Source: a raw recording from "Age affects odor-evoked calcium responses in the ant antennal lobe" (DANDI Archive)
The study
The authors image odour-evoked calcium signals in the antennal lobe of living clonal raider ants (Ooceraea biroi), about two weeks old (nurse-like) or two months old (forager-like), to ask whether odour coding differs with age. Ants received one of five general odorants, two alarm pheromones or paraffin oil solvent; odours were 3% or 48%.

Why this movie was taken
It is one of many recordings in that collection, not chosen for what it shows. A 61-day-old worker (clonal line B; ie1-DsRed, ObirOrco-QF2, 15xQUAS-GCaMP6s) is given 3% 4-methyl-3-heptanone, an alarm pheromone, triggered from 2.4 to 7.4 s. GCaMP6s reports calcium in Orco-positive olfactory sensory axons in the glomeruli. Right antennal lobe; up is lateral, right anterior. Two-photon; top row, mean of 4 planes 25-70 µm deep; bottom row, 4 planes 85-130 µm deep; glomeruli outside these are missed. Left, fluorescence; right, dF/F against the first 3 volumes (dark grey none, brighter rise, darker fall). 40 volumes, 1.21 s apart, 0-47.18 s; 0.385 µm pixels. Aligned in x and y only: depth shifts can cause flicker or mottling, bleaching slow dimming.

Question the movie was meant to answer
Does calcium in the antennal lobe change around the odour presentation, and if so where, when and for how long?

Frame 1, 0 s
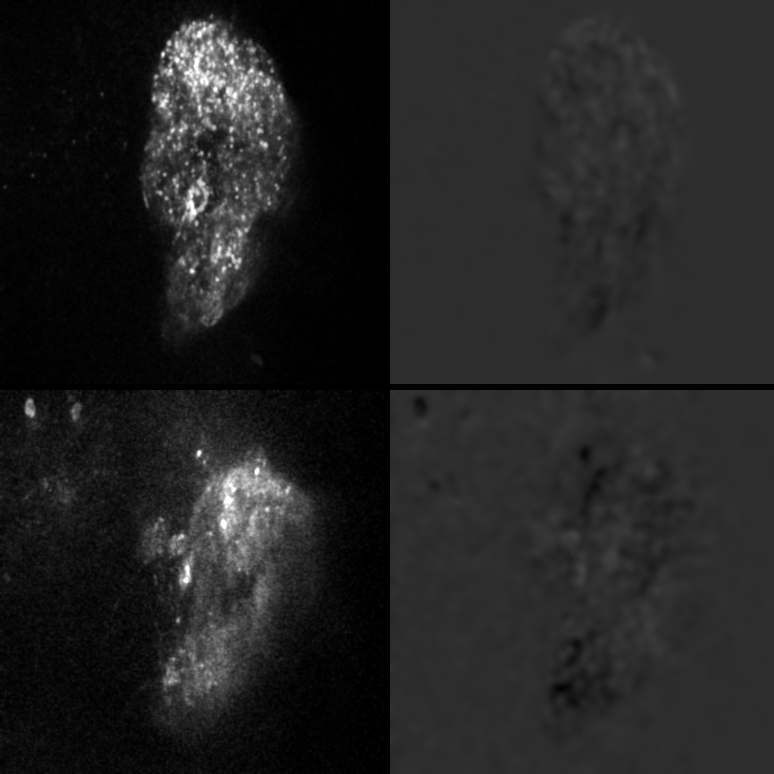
The sensory axons are at rest before the odour, in the right antennal lobe, the first olfactory relay of the ant brain. Each olfactory neuron in the antenna generally uses one main odorant receptor together with the co-receptor Orco, and axons sharing a receptor converge on a glomerulus; this species has about 500. Odour-driven spikes open calcium channels in the axon terminals, triggering transmitter release onto projection neurons and local interneurons. GCaMP6s is in the Orco-positive axons, so this movie reads the lobe's input, not its output.

Baseline GCaMP6s fluorescence outlines the lobe: densely speckled in the superficial planes, particularly laterally, probably from axon bundles and terminals, and more diffuse in the deeper ones, where scattering blurs glomerular borders. Brightness here combines expression, axon density and resting calcium, so bright spots need not be active.

The test is 4-methyl-3-heptanone, an alarm pheromone that, in earlier work on this ant, activated only a few glomeruli. dF/F is nearly flat, as expected for a volume that helps define its own baseline. A deep medial patch sits slightly below that baseline; this could be a small calcium fluctuation or a depth shift, but it precedes the odour and cannot be a response.

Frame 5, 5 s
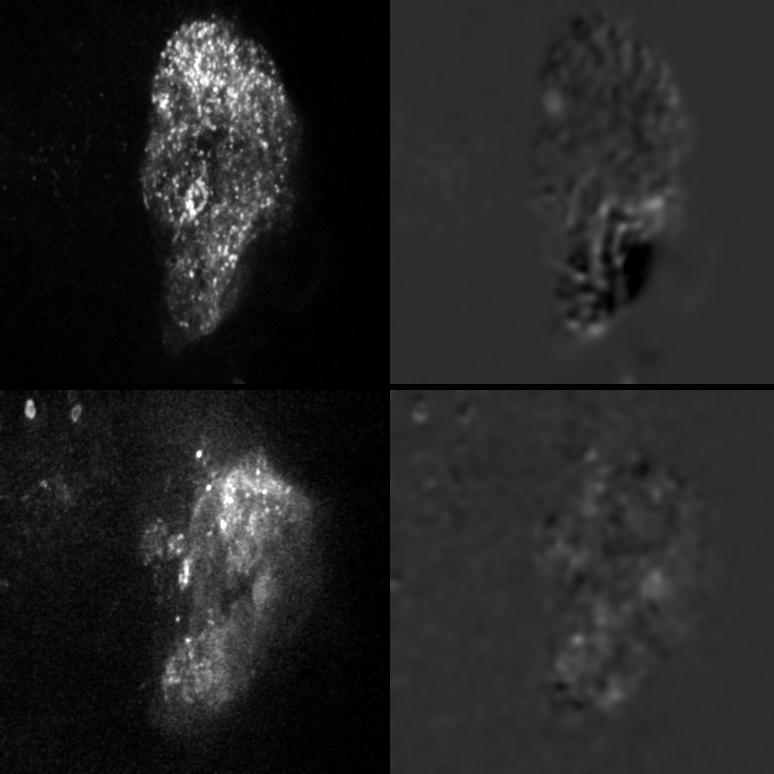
The sensory axons may be starting to answer the pheromone in two small places. By 5 s, about 2.4 s after the trigger, one round, glomerulus-sized spot brightens at the posterolateral edge of the superficial lobe and another in the deep planes near the anterior margin, over a rounded patch of neuropil. Neither has the paired bright and dark edges of displaced tissue, so calcium entry into axons sharing a receptor is plausible. Odour delivery and GCaMP6s's slow rise could explain the lag, but persistence is still needed to confirm it.

The largest change is probably movement. From 4 s the medial superficial lobe deforms and its anterior border draws back, leaving a strong dark patch flanked by alternating bands. Muscle contraction or haemolymph pressure could do this; whether the ant is reacting to the alarm odour cannot be told.

The deep medial patch flips between brighter and darker, which favours depth shifts over calcium there.

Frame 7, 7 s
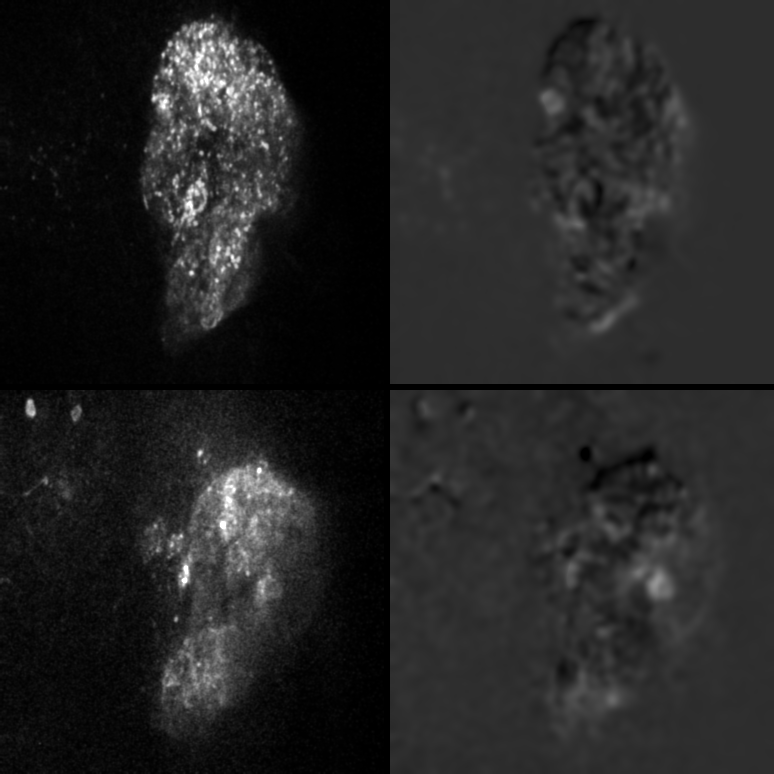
The sensory axons are probably answering the alarm pheromone in at least two glomeruli, with input sustained almost to the end of the odour pulse. The posterolateral superficial spot strengthens by 6 s to about 25% above baseline and holds at 7 s; the deep anterior one persists at 6 s and is clearly brighter at 7 s, at about 45%. Both stay in place while surrounding tissue shifts, which favours calcium over displacement. Repeated firing in axons sharing a receptor would keep calcium channels opening, and GCaMP6s, being slow to unbind calcium, would sum those spikes. Such sparse input fits the few-glomeruli coding reported for this pheromone.

A fine branched process outside the lobe, posterior to it, also brightens at 5-6 s and holds. It could be an active labelled fibre, but it was barely visible before and the tissue is moving, so it may simply have entered the sampled planes.

Movement still limits the reading. The medial superficial dark patch fades between 6 and 7 s as tissue moves partly back, so it was not lasting calcium loss. At 7 s the deep lateral border darkens sharply and a bright spot beside it nearly vanishes, probably a depth shift, which may also exaggerate the deep glomerulus's latest rise and its faint halo.

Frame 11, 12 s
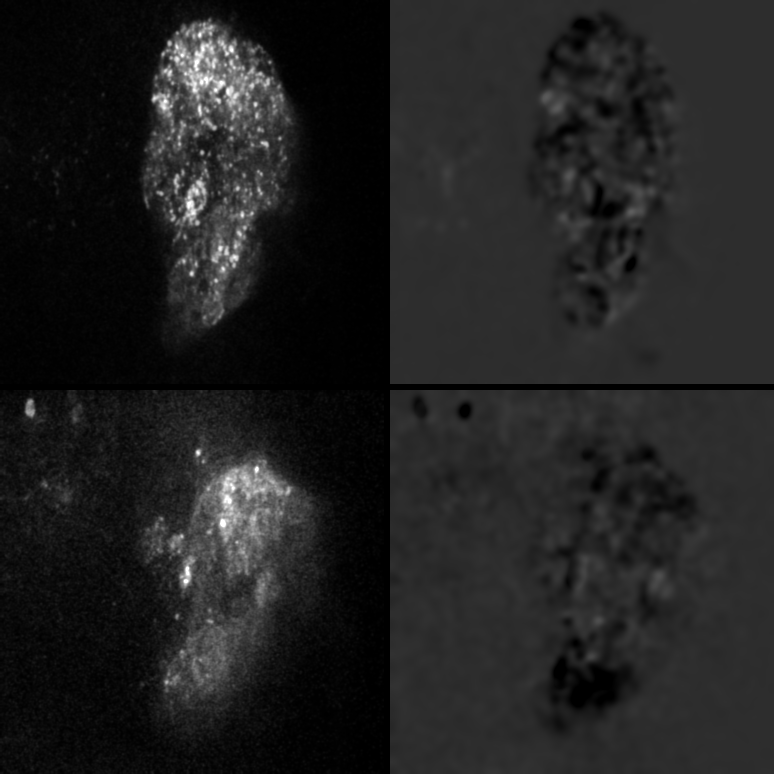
The two responding glomeruli keep receiving raised calcium input after the pheromone trigger ends at 7.4 s. Both hold close to their full rise through 11 s, about 40% above baseline in the deep anterior glomerulus and 25% in the posterolateral superficial one. Dark streaks cross the superficial one from 10 s, but its average level does not fall. Persistence in the same places, with the deep halo shrinking around a stable core, strengthens the case for real odour input. Lingering odour, continued firing, slow calcium clearance by the axons and GCaMP6s's slow decay could all contribute to the outlasting signal.

At 12 s both drop together within one volume, the deep one to about a third and the superficial one to about half. The drop may be largely a depth shift. In that volume the medial deep neuropil darkens strongly and loses its speckled texture, the lateral dark border breaks up, cells outside the lobe dim, and the superficial lobe as a whole loses some brightness. Inhibition of axon terminals could lower calcium, but would not explain these simultaneous changes in structure.

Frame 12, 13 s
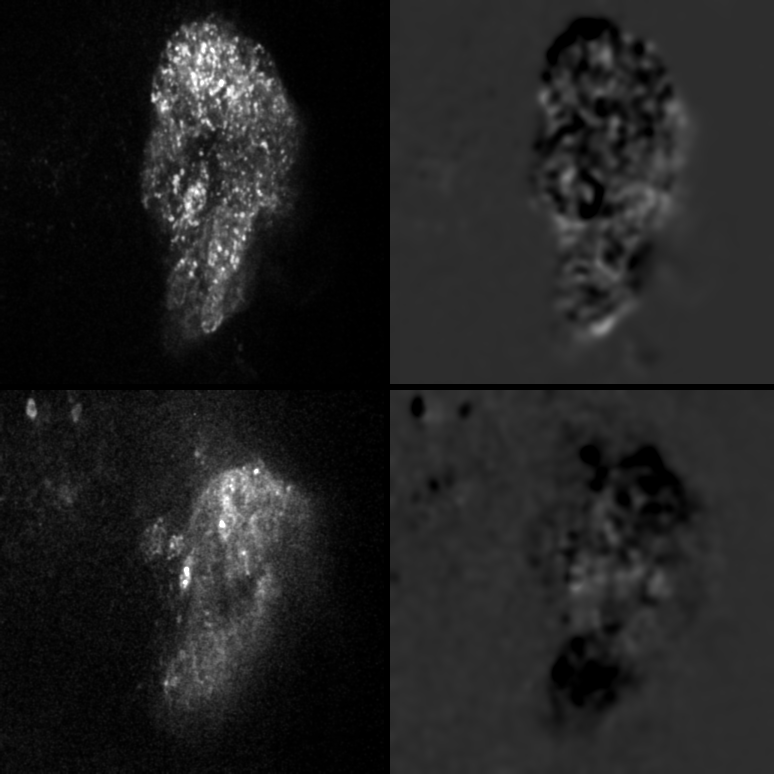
The antennal lobe is moving again, about 6 s after the odour trigger ended, and this now hides most of the odour-driven calcium signal. In the superficial planes the lateral rim darkens while the anterior border and medial tip brighten, and curved bright and dark bands appear around internal structures. That pattern fits the whole lobe shifting or tilting toward its medial and anterior sides, probably driven by muscle or haemolymph pressure. The deep lateral border and a neighbouring spot darken at the same time, and cells outside the lobe change too, so a loss of calcium in the axons is an unlikely cause.

The deep anterior glomerulus remains weakly bright in its original place, consistent with residual calcium. The posterolateral superficial glomerulus can no longer be separated from the mottling. A new diffuse brightening in the central deep neuropil arises during this movement, so it is not good evidence that more glomeruli have been recruited.

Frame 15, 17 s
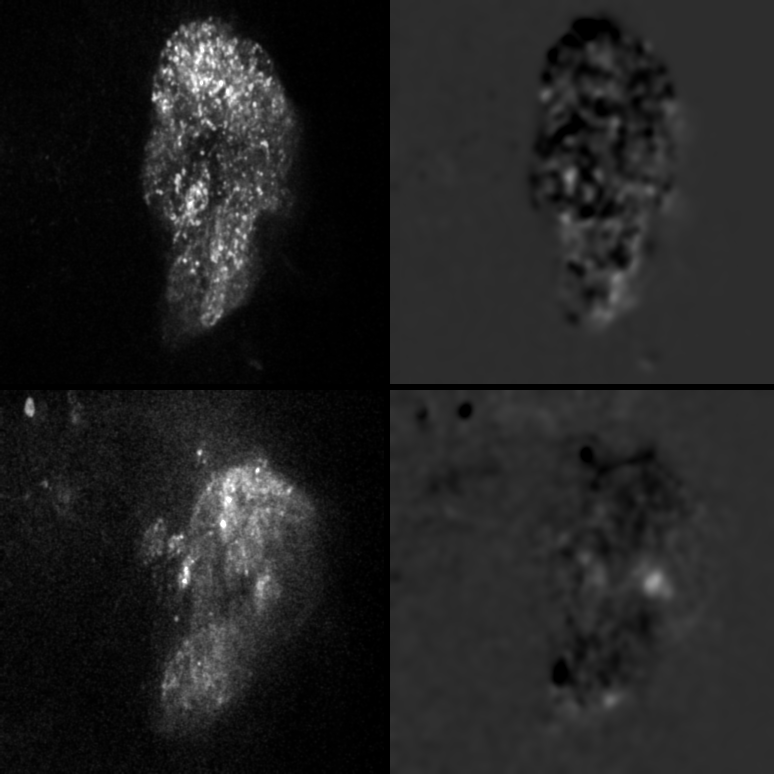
The deep anterior glomerulus probably still holds raised calcium about 10 s after the odour trigger ended. Its signal is barely visible at 15 s, returns at 16 s and is compact and bright in its original place at 17 s, as strong as during the odour. The neuropil around it recovers together with it: the dark medial patch regains its speckled texture, the lateral border comes closer to baseline and the diffuse central brightening fades. The deep lobe is therefore probably moving back toward its starting depth and bringing the glomerulus into view again, so its drop at 12 s was probably more displacement than calcium recovery.

Lingering pheromone or continued firing in these axons could sustain the signal alongside slow calcium and GCaMP6s decay. A fresh burst of input, or a residual tilt exaggerating the rise, cannot be excluded. The fading central brightening gives no support for wider glomerular recruitment.

The superficial lobe remains mottled and mostly dark. Its posterolateral glomerulus shows through at 15-16 s, about 20% above baseline in its original place, then weakens again at 17 s. Its axons may therefore also still hold raised calcium, though a signal this close to the mottling is weak evidence alone.

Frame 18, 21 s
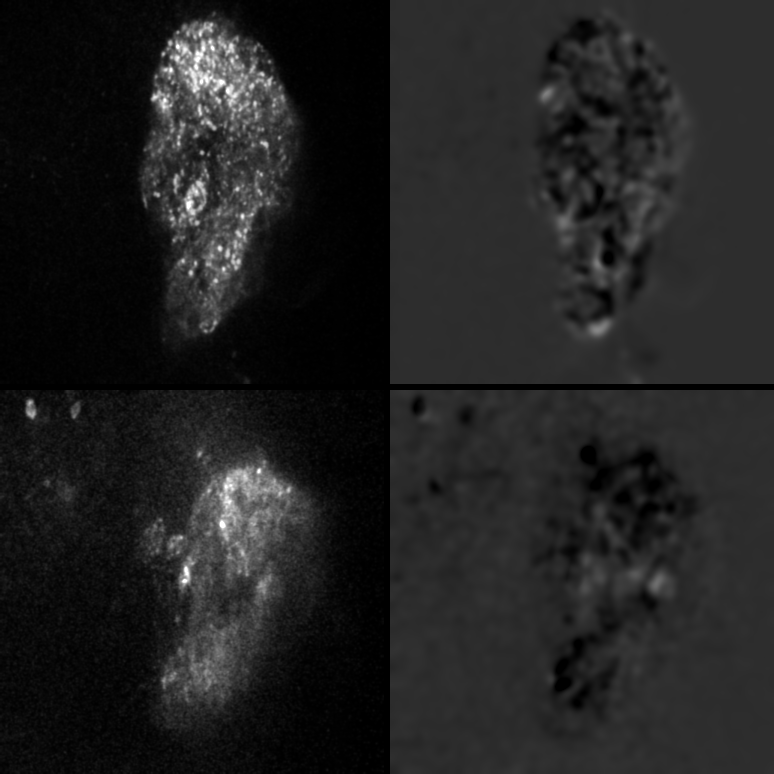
Axons of both pheromone-responsive glomeruli probably still hold raised calcium about 12 s after the odour trigger ended. At 19 s the superficial lobe settles close to its starting position and most of its mottling fades, exposing the posterolateral glomerulus as a compact, round spot in its original place, about as bright as during the odour. The deep anterior glomerulus, faint at 18 s, is also distinct again at 19 s. That both stand out when movement is least argues that the signal is calcium, and the rest of the sampled lobe shows no comparable spot, so the input remains sparse. The posterolateral glomerulus's drop at 12 s was therefore probably at least partly displacement, although renewed firing is possible.

By 21 s the lobe is moving again: its medial tip shifts and brightens at the edge, the deep medial neuropil loses its speckle, and cells outside the lobe change. Both glomeruli dim by only about a quarter and remain the brightest compact spots at their depths, so this small fading cannot be read as calcium clearance.

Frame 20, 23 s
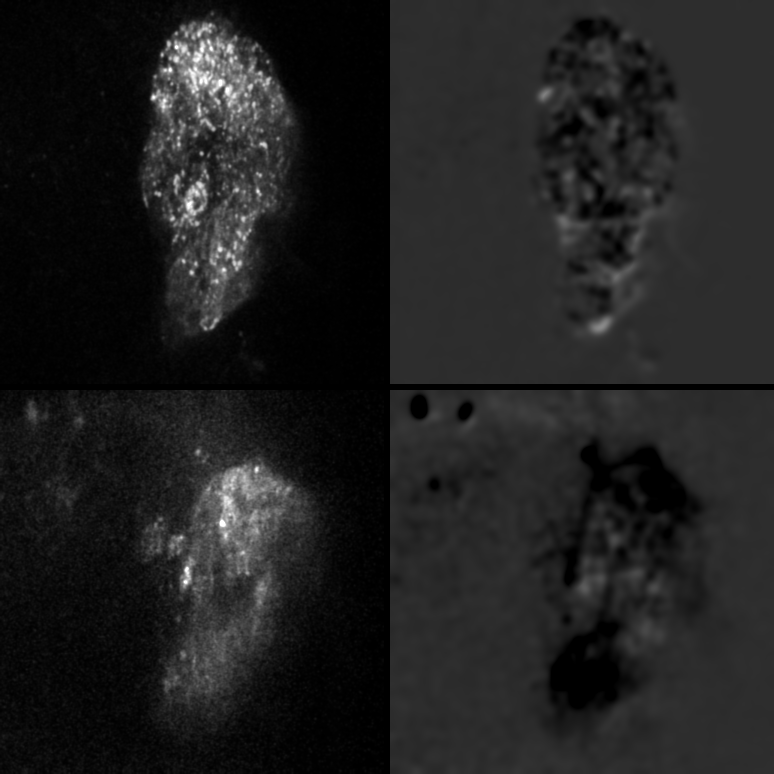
The deep antennal lobe is probably moving out of its starting depth again, strongly enough to hide its pheromone response. Between 21 and 23 s its medial neuropil darkens into a solid patch and loses its speckle, the lateral margin darkens, and two cells outside the lobe fade one after the other. Synaptic inhibition of Orco axons would not dim those separate cells too. The deep anterior glomerulus fades at 22 s and is indistinct by 23 s, so its calcium can no longer be followed. A weak, patchy central brightening returns with the movement, as at 13 s, again giving no good evidence of recruitment. A recurring muscle contraction or haemolymph pulse could cause both episodes.

The posterolateral superficial glomerulus holds at about 20% above baseline at 22-23 s, roughly two-thirds of its level at 19 s, and is still among the brightest compact spots in the superficial lobe. Its axons may therefore still hold raised calcium about 16 s after the trigger ended, though the mottling around it leaves room for displacement.

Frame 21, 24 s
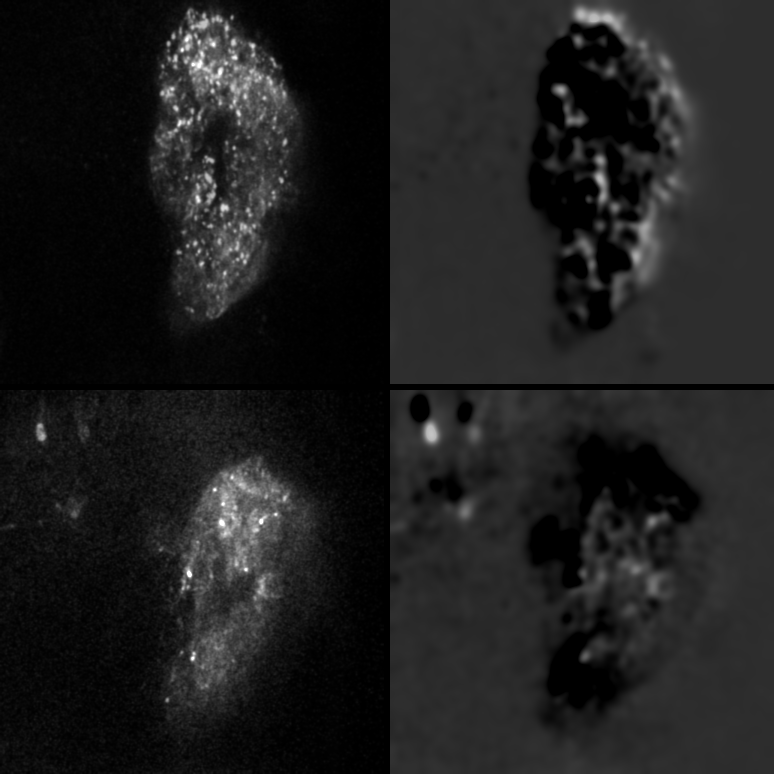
The antennal lobe and tissue beside it are making a larger, faster movement, so calcium input to the pheromone-responsive glomeruli cannot be measured here. Within one volume the superficial lobe slides about 3 µm laterally and anteriorly: its lateral and anterior rims brighten as neuropil enters new ground, while its posterior side and medial tip darken. A ring-shaped labelled structure breaks up and a dark core opens, and a labelled cluster beside the deep posterior border disappears, so depth probably changes too.

The two cells outside the lobe jump about 10 µm, mainly medially and partly anteriorly, leaving paired dark and bright outlines. The deep lobe shifts only about 1.5 µm medially. Because these tissues move by such different amounts, and the cells move medially while the superficial lobe moves laterally, the brain is probably deforming or tilting rather than sliding as one piece; muscle contraction remains a plausible cause.

The posterolateral bright spot appears displaced anteriorly and drawn out, perhaps the glomerulus carried along. A rounded deep patch at the anterior margin brightens, but sharp puncta appear elsewhere too, so renewed odour input is unproven.

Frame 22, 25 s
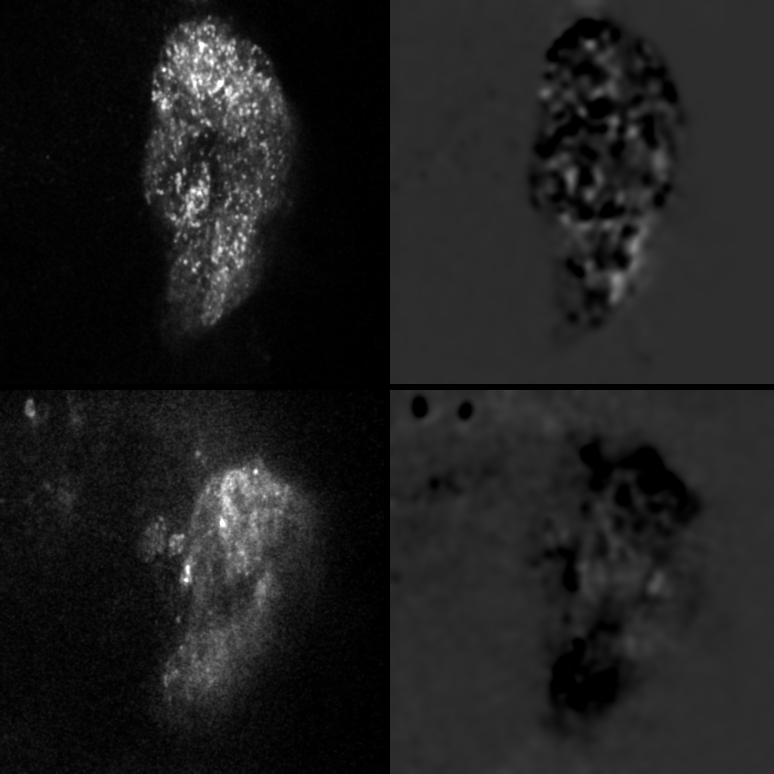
The antennal lobe springs most of the way back within one volume, so the sudden change at 24 s was a reversible movement rather than loss of calcium from the sensory axons. The superficial lobe returns posteriorly and medially: the bright lateral rim disappears, the posterior side loses most of its dark edge, and the ring-shaped axon structure re-forms. A rounded labelled cluster beside the deep posterior border also reappears. A brief muscle contraction followed by elastic recoil would fit this speed.

Recovery is incomplete. The two cells outside the lobe are back near their original places but remain dim, and the deep medial neuropil stays dark, so these tissues are probably still out of their starting depth.

A weak, compact brightening persists at the deep anterior margin, near the pheromone-responsive glomerulus. Residual axonal calcium about 18 s after the trigger ended is possible, but displacement could also produce it. The posterolateral superficial glomerulus is lost in mottling, so its calcium cannot be judged.

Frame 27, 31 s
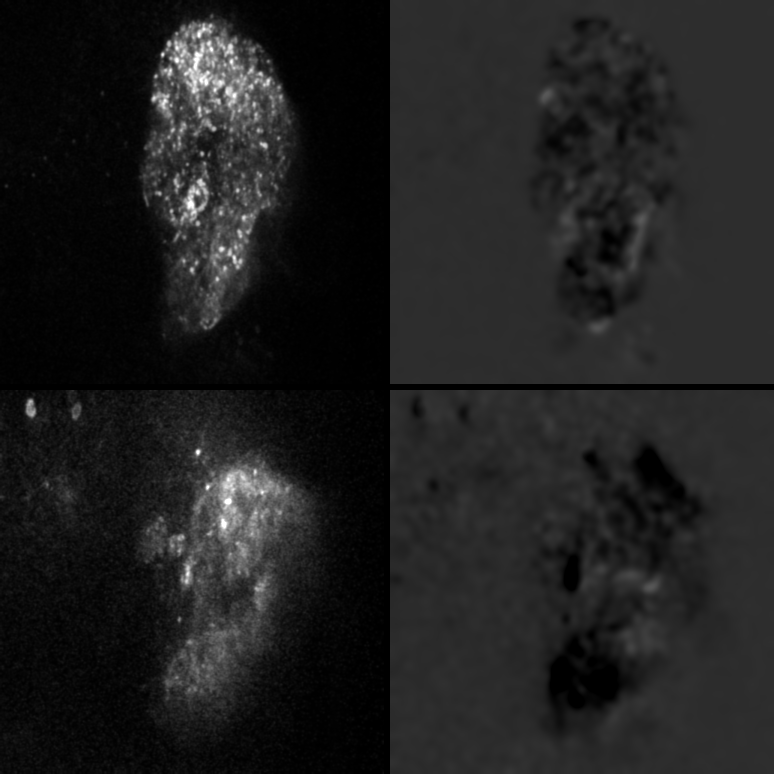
The superficial antennal lobe relaxes back toward its resting position, bringing its pheromone-responsive glomerulus into view again. Most of the mottling drops away abruptly at 28 s, returns slightly, then falls further by 31 s. A small bright spot emerges at the posterolateral edge from 29 s and remains at 31 s, where the glomerulus stood out before, at about half its rise during the odour. Its axons may therefore still hold some raised calcium about 24 s after the trigger ended, through lingering odour, continued firing or slow clearance, though leftover displacement could mimic so small a signal.

The deep lobe settles less completely. The two cells outside it regain brightness one after the other, consistent with displacement having dimmed them. The deep anterior glomerulus brightens at 28 s just as the dark medial neuropil shrinks, then weakens to a streak as that patch darkens again. This coupling suggests that depth, more than new odour input, sets its visibility, so its calcium decay still cannot be timed.

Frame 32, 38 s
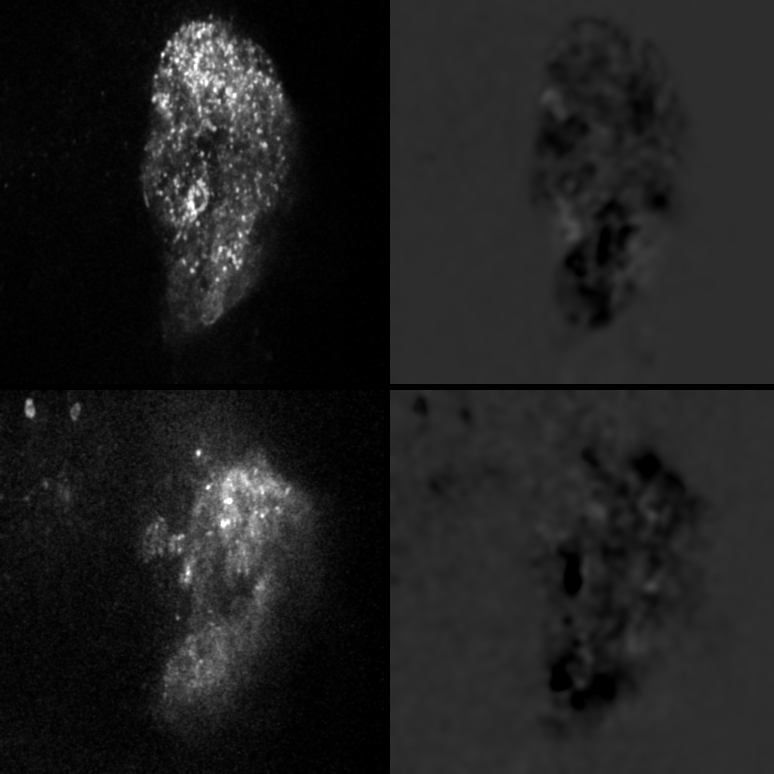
The two pheromone-responsive glomeruli now seem to part ways about 30 s after the trigger ended: the deep one is close to baseline, while the superficial one probably keeps some raised calcium. The posterolateral superficial glomerulus stands out as a small spot at 33-34 s, when the superficial lobe is calmest, still at about half its rise during the odour. It is lost in mottling at 36 s and returns only faintly at 38 s.

The deep anterior glomerulus is compact and bright at 33 s as the dark medial neuropil breaks up, and nearly vanishes at 34 s as that patch becomes solid again, which supports depth setting its visibility. By 36-38 s, however, the patch has shrunk again and its speckle has partly returned, yet the glomerulus is only a faint point. That hints at real calcium clearance, though the tissue is not fully back in place.

The diffuse central deep brightening fades as well, and no new glomerulus holds a signal. The medial superficial lobe keeps shifting, with its tip edge brightening briefly at 35 s and dark patches deepening at 36 s, probably from small recurring movements.

